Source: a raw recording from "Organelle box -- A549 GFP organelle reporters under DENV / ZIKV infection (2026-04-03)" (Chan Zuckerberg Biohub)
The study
Live A549 human lung adenocarcinoma cells, each well carrying one GFP-tagged organelle marker, were imaged in 3D every 6 h on a spinning-disk confocal under four conditions: two uninfected replicate wells, Dengue virus and Zika virus. The collection allows organelles to be compared with and without infection.

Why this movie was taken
It is one of 18 uninfected control fields (wells A1 and B1) for the LAMP1 marker; this one is from well A1, and no virus was added. Left panel, grey: GFP-tagged LAMP1, a marker for lysosomes, as a maximum projection that may not span the cells' whole depth, shown with gamma 0.7; the brightest parts can saturate. Right panel, grey: label-free phase of the same field, one plane, reconstructed from brightfield. Nucleus and membrane predictions are not shown. 0.352 µm per pixel. Only 4 frames, at 0, 6, 12 and 18 h after the first frame, so cells can move, divide or detach unseen between frames. Contrast is fixed; bleaching, drift and focus are not corrected. Fields of one well may overlap and are not independent replicates. Nobody chose this field for what it shows; it may be uneventful.

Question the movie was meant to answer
Without virus, how do the LAMP1 signal (amount, distribution) and the cells' number, shape and position compare across the four time points?

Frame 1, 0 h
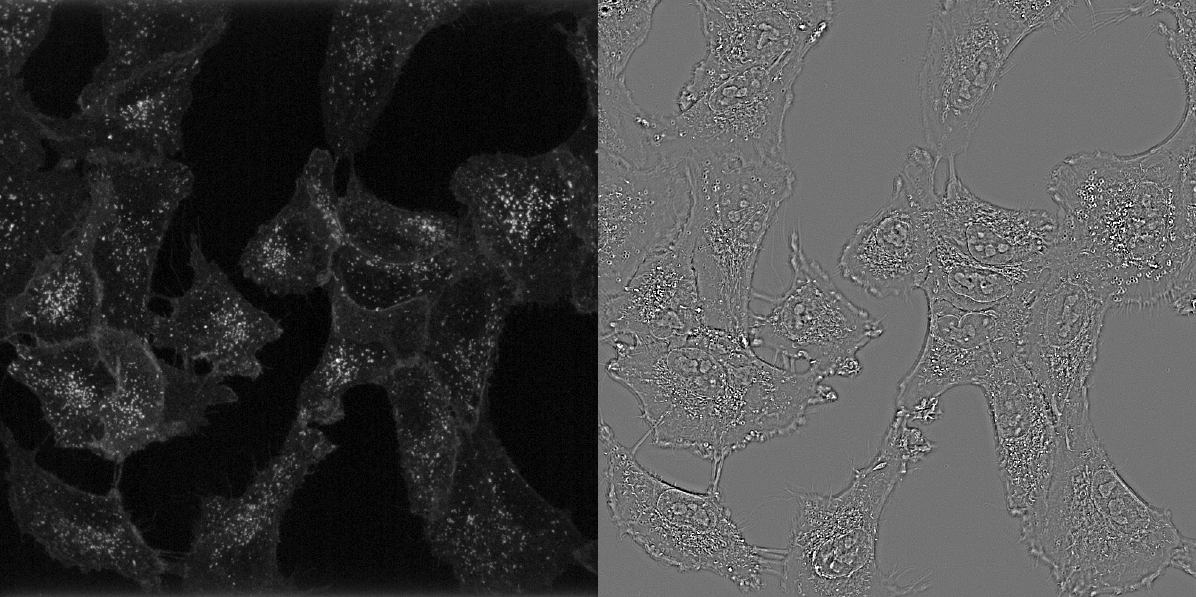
These A549 cells, an epithelial line from a lung adenocarcinoma, are at rest in the sense that matters here: uninfected, well spread and sub-confluent, they touch in irregular clusters and leave open substrate they could migrate or divide into. LAMP1-GFP sits in the membrane of lysosomes and late endosomes, the acidic compartments that digest endocytosed and autophagic cargo. In other work, dynein draws these organelles along microtubules toward the centrosome, kinesins carry them outward, and nutrients and growth signals shift the balance.

Both arrangements appear now. Many cells gather LAMP1 puncta into a cloud beside the nucleus, while elongated neighbours scatter theirs through the cytoplasm, and the amount differs from cell to cell, probably from uneven expression as well as lysosome content. LAMP1 also faintly outlines cell edges, junctions and thin protrusions, consistent with a plasma-membrane pool from lysosome exocytosis or from newly made protein routed via the surface; the tag's expression may enlarge it.

In phase, nuclei with prominent nucleoli, ruffled margins and thin strands bridging some neighbours suggest healthy, adherent, probably motile cells; I see no clearly rounded mitotic cell. The later time points will show how far growth and movement alone change lysosomes, the baseline for judging Dengue or Zika effects.

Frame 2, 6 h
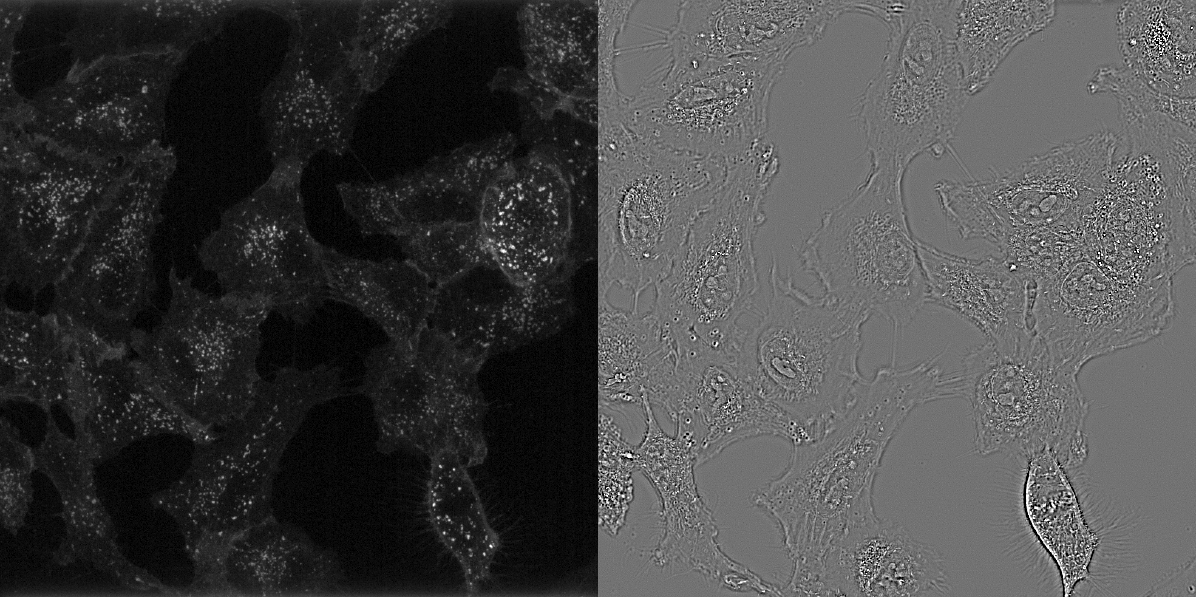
The A549 cells have rearranged extensively, migrating and spreading so that the left and central clusters now meet across part of the gap that separated them. Six hours is long enough that I can match few cells with confidence, and a change in cell number cannot be separated from cells crossing the field's edge.

Lysosomes largely keep their organisation: several well-spread cells hold a LAMP1 cloud beside the nucleus, while an elongated cell lines puncta up along its axis. A thin file of signal beside one central cloud fits organelles on a microtubule, or a lysosomal tubule; one frame cannot give its direction. Most puncta look somewhat dimmer, which bleaching or focus could explain.

Two cells differ. One is now a thick, refractile spindle fringed with fine fibres, probably retraction fibres marking a wider, earlier footprint. No outlined nucleus is clear in it, and a band of dense material crosses a punctum-poor zone, so a metaphase plate is possible but unproven; rounding mitotic cells and detaching interphase cells both leave such fibres [PMC10165398].

The other, in the right cluster, is probably the bright cell that stood there at 0 h. It has become more compact, with a bright LAMP1 outline, and its large puncta have moved outward: their mean distance from the centre of the group rose from about 8 to 11 µm, leaving the middle nearly empty. A nucleus with nucleoli seems to persist there, so mitosis is unlikely. Contraction stacks membrane in projection, so brightness need not mean more lysosomes.

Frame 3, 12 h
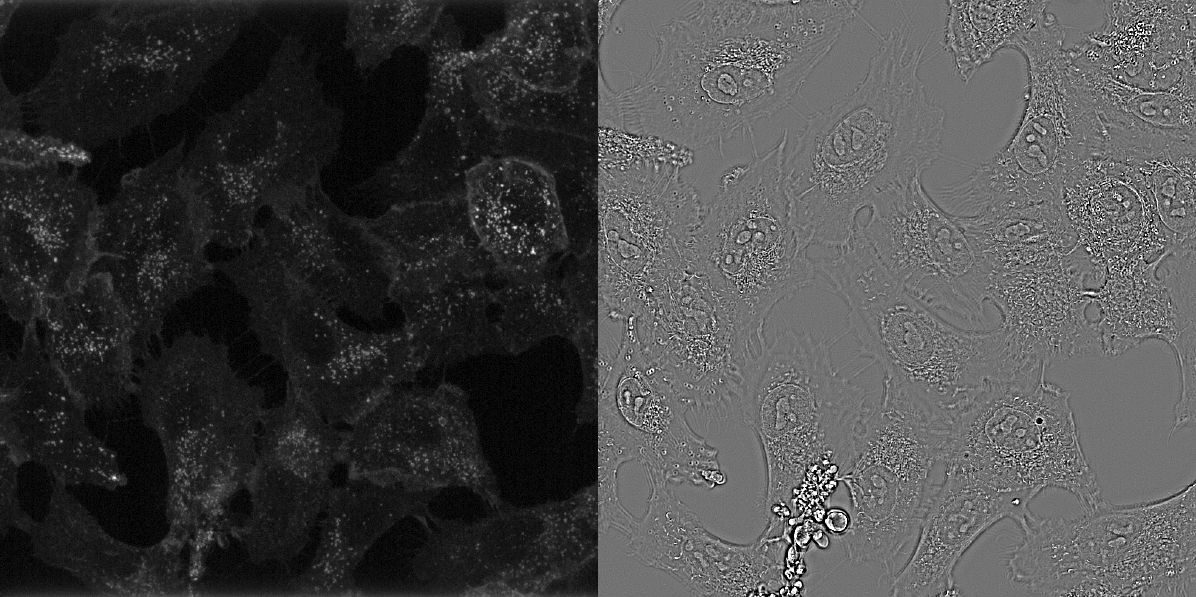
The A549 cells keep migrating and flattening, and broad lamellae now cover much of the central open ground; cell cover rises from about three quarters to about 85-90% of the field. Lysosomes largely stay out of these sheets: one cell beside the remaining central gap extends a nearly punctum-free lamella into it and holds its LAMP1 cloud on the far side of the nucleus. This fits dynein-driven clustering near the centrosome in a polarised cell. Fine strands still cross the gap, probably retraction fibres or residual contacts.

The bright cell in the right cluster appears to persist, now with a distinct nucleus. Its puncta remain large but are drawing back around that nucleus, so the dispersal of 6 h is already reversing, probably by inward transport or a change in cell shape.

The refractile spindle is no longer recognisable; it may have respread, divided or left. A clump of round, blebbed bodies, resembling apoptotic remnants, now sits at the rear of the lamella-bearing cell and runs out of the field. Parts of it coincide with hazy and finger-like LAMP1 signal while one large round body has little, so the remnants may carry LAMP1-GFP of their own or lie against a labelled cell. Their origin is unseen. Neighbours remain spread, so I see no general toxicity.

Puncta elsewhere stand out less, yet the field's total LAMP1 signal does not fall, so bleaching alone is a poor explanation; focus, thinner cells or a shift toward diffuse signal could contribute.

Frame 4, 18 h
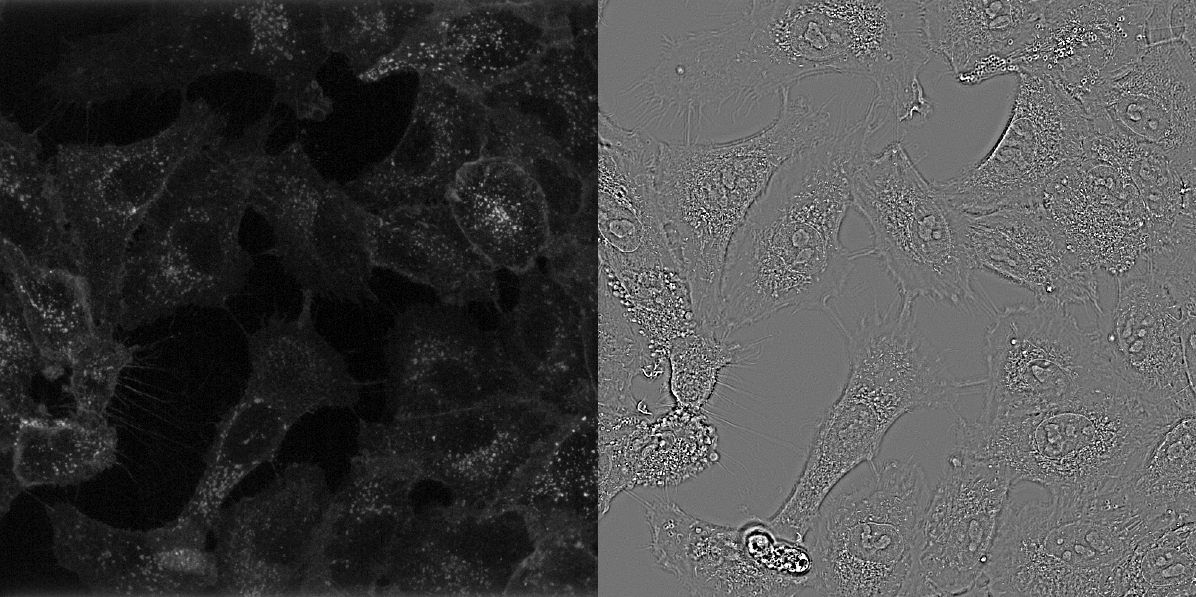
The A549 cells keep exchanging territory rather than steadily covering it: cell cover hardly changes from 12 h. Spread cells now fill the gap at the right, while a wider cell-free gap has opened left of centre. Compact, granular cells at its left edge, some with rounded surface bulges, trail many thin fibres across it, probably retraction fibres left on recently vacated substrate. Contraction, a mitotic shape change or stress could each explain them. Migration from neighbouring areas or unseen division could have filled the right side, so I cannot infer net growth.

Lysosomes still follow cell shape. The elongated central cell is probably the lamella-bearing cell of 12 h, since its tail still ends beside the blebbed clump; its narrowing would help open the gap. It keeps a broad, punctum-poor end and gathers LAMP1 behind its nucleus, toward the narrow end, consistent with a polarity maintained while it moved.

The bright right-hand cell, apparently the same one, has finished regrouping its lysosomes: over 60% of its bright punctum signal lies within 7 µm of the cluster's centre, against about 40% at 12 h. The puncta look finer, but they are also dimmer, so shrinkage is uncertain. Inward transport or projection could explain the cluster.

A blebbed clump, probably the same, is now compact with a smooth outline. Diffuse LAMP1 signal fills one lobe while the round body beside it has almost none. That could be a corpse's own LAMP1-GFP, a digestive compartment, or a labelled cell above or below; there is no clear rim to prove engulfment. Uninfected cells thus vary widely in lysosome position and brightness.

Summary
Lysosomes in these uninfected A549 cells keep a recognisable organisation while the cells carrying them are continually rearranged. Motor proteins are known to set lysosome position, dynein pulling organelles inward and kinesins outward along microtubules [PMC9452499]. At 0 h, LAMP1 puncta gather beside many nuclei but are scattered in elongated neighbours, and open substrate separates the clusters. By 6 h the cells have migrated and joined clusters. One is a thick spindle with probable retraction fibres and a dense band that may be a metaphase plate; a bright right-hand cell, probably present from 0 h, is compact with its large puncta pushed outward. By 12 h, thin lamellae with few puncta cover much of the central ground, that bright cell's puncta are drawing inward, and a blebbed, apoptotic-looking clump with some LAMP1 signal has appeared. By 18 h the right side is filled, a gap has opened left of centre beside compact, fibre-trailing cells, and the bright cell holds its puncta in a central cluster. Puncta stand out progressively less, but their juxtanuclear and scattered arrangements persist. The monolayer is dynamic, with occasional probable death and no general deterioration.

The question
Partly answered. LAMP1 distribution is clearest: juxtanuclear clouds and scattered puncta coexist in all four frames, with lamellae largely excluded at 12 and 18 h. The field's total LAMP1 signal is nearly unchanged from 0 to 18 h (within about 10%), although cells cover more ground, so signal per cell area falls by roughly 15%. The brightest puncta lose about a third of their contrast while diffuse signal falls much less. Three other uninfected fields, two from the second well, also show puncta fading relative to diffuse signal. Uniform bleaching does not fit this; focus, flattening, incomplete projection or redistribution to other membranes could, so it should not be read as lysosome loss. Cells cover about 70-75% of the field at 0 h, 74-80% at 6 h and 85-90% at 12 and 18 h, and more nuclei seem present by eye; division, immigration and spreading cannot be separated. Cell shape and position change strongly at every interval, with many cells flatter by 12 h and some compact at 18 h. One field cannot measure well-to-well variation.

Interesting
1. The bright right-hand cell appears to disperse and regroup its lysosomes: a broad central cloud at 0 h, large peripheral puncta at 6 h, partial return at 12 h and a tight cluster at 18 h (mean distance from the cluster's centre about 8, 11, 10 and 6 µm). This could be reversible motor-driven repositioning or a change in cell shape and projection; later puncta are dimmer, so a true change in size is uncertain. Identity is probable. Frequent 3D imaging with a dextran load and an acidity probe would separate these.

2. The blebbed clump overlaps LAMP1 signal at 12 h and, more compact, at 18 h, when haze fills one lobe but not the round body beside it. It may be a corpse that carries its own LAMP1-GFP, a corpse being engulfed and digested, or remnants lying over a labelled cell. Confidence is low, and the clump ran out of the field at 12 h. Annexin V, a pH-sensitive corpse label and optical sections could show enclosure and acidification.

3. A polarised cell, probably the same one at 12 and 18 h, holds its lysosomes on the side of the nucleus away from a broad lamella. The arrangement is fairly clear, but migration direction is inferred. It could reflect a rearward centrosome or nuclear positioning. Minute-scale tracking with a centrosome marker, plus dynein inhibition, would test this.

